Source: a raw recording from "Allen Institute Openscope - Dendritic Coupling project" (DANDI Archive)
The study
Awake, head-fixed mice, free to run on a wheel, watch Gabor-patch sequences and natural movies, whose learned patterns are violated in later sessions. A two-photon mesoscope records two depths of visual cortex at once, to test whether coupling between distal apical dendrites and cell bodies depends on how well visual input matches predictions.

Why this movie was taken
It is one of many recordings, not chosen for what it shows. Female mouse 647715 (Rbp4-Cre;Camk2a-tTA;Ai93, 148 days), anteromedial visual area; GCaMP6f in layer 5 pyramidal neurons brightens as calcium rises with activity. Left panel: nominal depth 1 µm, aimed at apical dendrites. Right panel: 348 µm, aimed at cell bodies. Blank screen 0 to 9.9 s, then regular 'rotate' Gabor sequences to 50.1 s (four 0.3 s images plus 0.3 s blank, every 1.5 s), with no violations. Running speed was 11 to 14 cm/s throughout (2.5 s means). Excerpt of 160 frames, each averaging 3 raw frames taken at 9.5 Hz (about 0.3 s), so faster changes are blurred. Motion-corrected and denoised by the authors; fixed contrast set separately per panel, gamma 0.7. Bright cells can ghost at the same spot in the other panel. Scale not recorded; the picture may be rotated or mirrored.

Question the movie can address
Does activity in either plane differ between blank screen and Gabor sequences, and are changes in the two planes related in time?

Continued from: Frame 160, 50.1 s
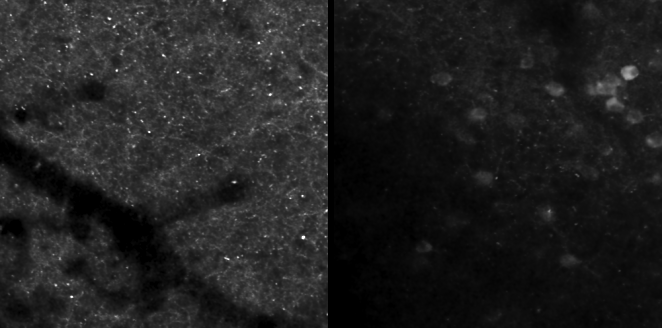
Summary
Layer 5 pyramidal neurons receive much of their feedforward drive around the soma and long-range feedback on apical tufts; dendritic calcium spikes and back-propagating spikes can link the two ends. Here both depths showed sparse calcium events on a steady background. During blank screen, one clustered soma cleared a transient (0 to 2.8 s), a superficial branch lit (3.5 s), and other somata fired, three together at 9.5 s. After Gabor onset, a different soma at the cluster's edge became the brightest, with eleven bursts (peaks 12.3, 13.9, 14.8, 16.4, 19.9, 20.8, 24.3, 25.5, 28.4, 36.3 and 45.1 s), and a bent superficial process far from its ghost filled with most of them. The starting cell fired again at 18.9 s, and an overlapping neighbour at 12.6, 36.6 and 48.5 s. The lower soma fired at 17.0, 20.5, 30.6, 31.8 and 33.1 s. A superficial arbor beside the vessel filled at 21.7 and again at 42.9 s, another group of branches at 27.4 and 34.0 s, usually clearing within about a second. The movie ended quietly (50.1 s).

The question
Partly answered. One soma clearly differed: all eleven bursts of the brightest cell came during Gabors, and each began 0.2 to 0.7 s into a sequence, in 11 of 26 complete sequences. Irregular firing would rarely align so well, so it was probably driven by the first or second image. Responses became rarer later, and another day's recording of the same mouse did not clearly repeat this timing. The other somata showed no comparably clear locking, and some fired during blank screen. Superficial processes lit about four times more area per frame during Gabors, but there was only one 9.9 s blank period, the other recording showed no such difference, and this plane had no reliable phase. Running was steady; arousal and eye movements are unknown.

The planes were related in time for some cells. The bent process followed the brightest soma in nine of eleven bursts (correlation about 0.86; at most 0.37 when shifted in time), and a process at the corresponding place tracked that soma on the other day. It rose no later than the soma's signal and cleared sooner, but 0.3 s averaging hides which end led. Small superficial spots also repeatedly accompanied the central soma and two clustered cells. No branch was traced anatomically, so this is strong evidence for coupling, not proof. Other events stayed in one plane: deep at 20.5 s, superficial at 21.7 and 42.9 s.

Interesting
First, the brightest soma and the bent process probably show both ends of one neuron, with high confidence in the synchrony and fair confidence in kinship. The process barely filled at 20.8 and 25.5 s. In V1, almost all tuft events are seen in the soma, while roughly 40% of somatic events fade before the tuft [PMC6974354], so weaker bursts failing to reach it is plausible. Tracing the trunk and imaging faster would test this.

Second, separated segments of the arbor beside the vessel, including one across it, rose and fell together twice (21.4 to 22.1 and 42.6 to 43.2 s) without a consistent somatic partner. They are probably one tuft whose parent lies outside the deep field. I am confident of the synchrony, not the cause. Imaging a wider or thicker deep volume would test it.

Third, the brightest soma's early-sequence bursts could be a response to an image, or a response to sequence onset shaped by learning. It responded in 9 of the first 13 sequences but 2 of the last 13, perhaps adaptation or a change of state, with low confidence. Many repeats, with images reordered or omitted, plus pupil tracking, would separate these.

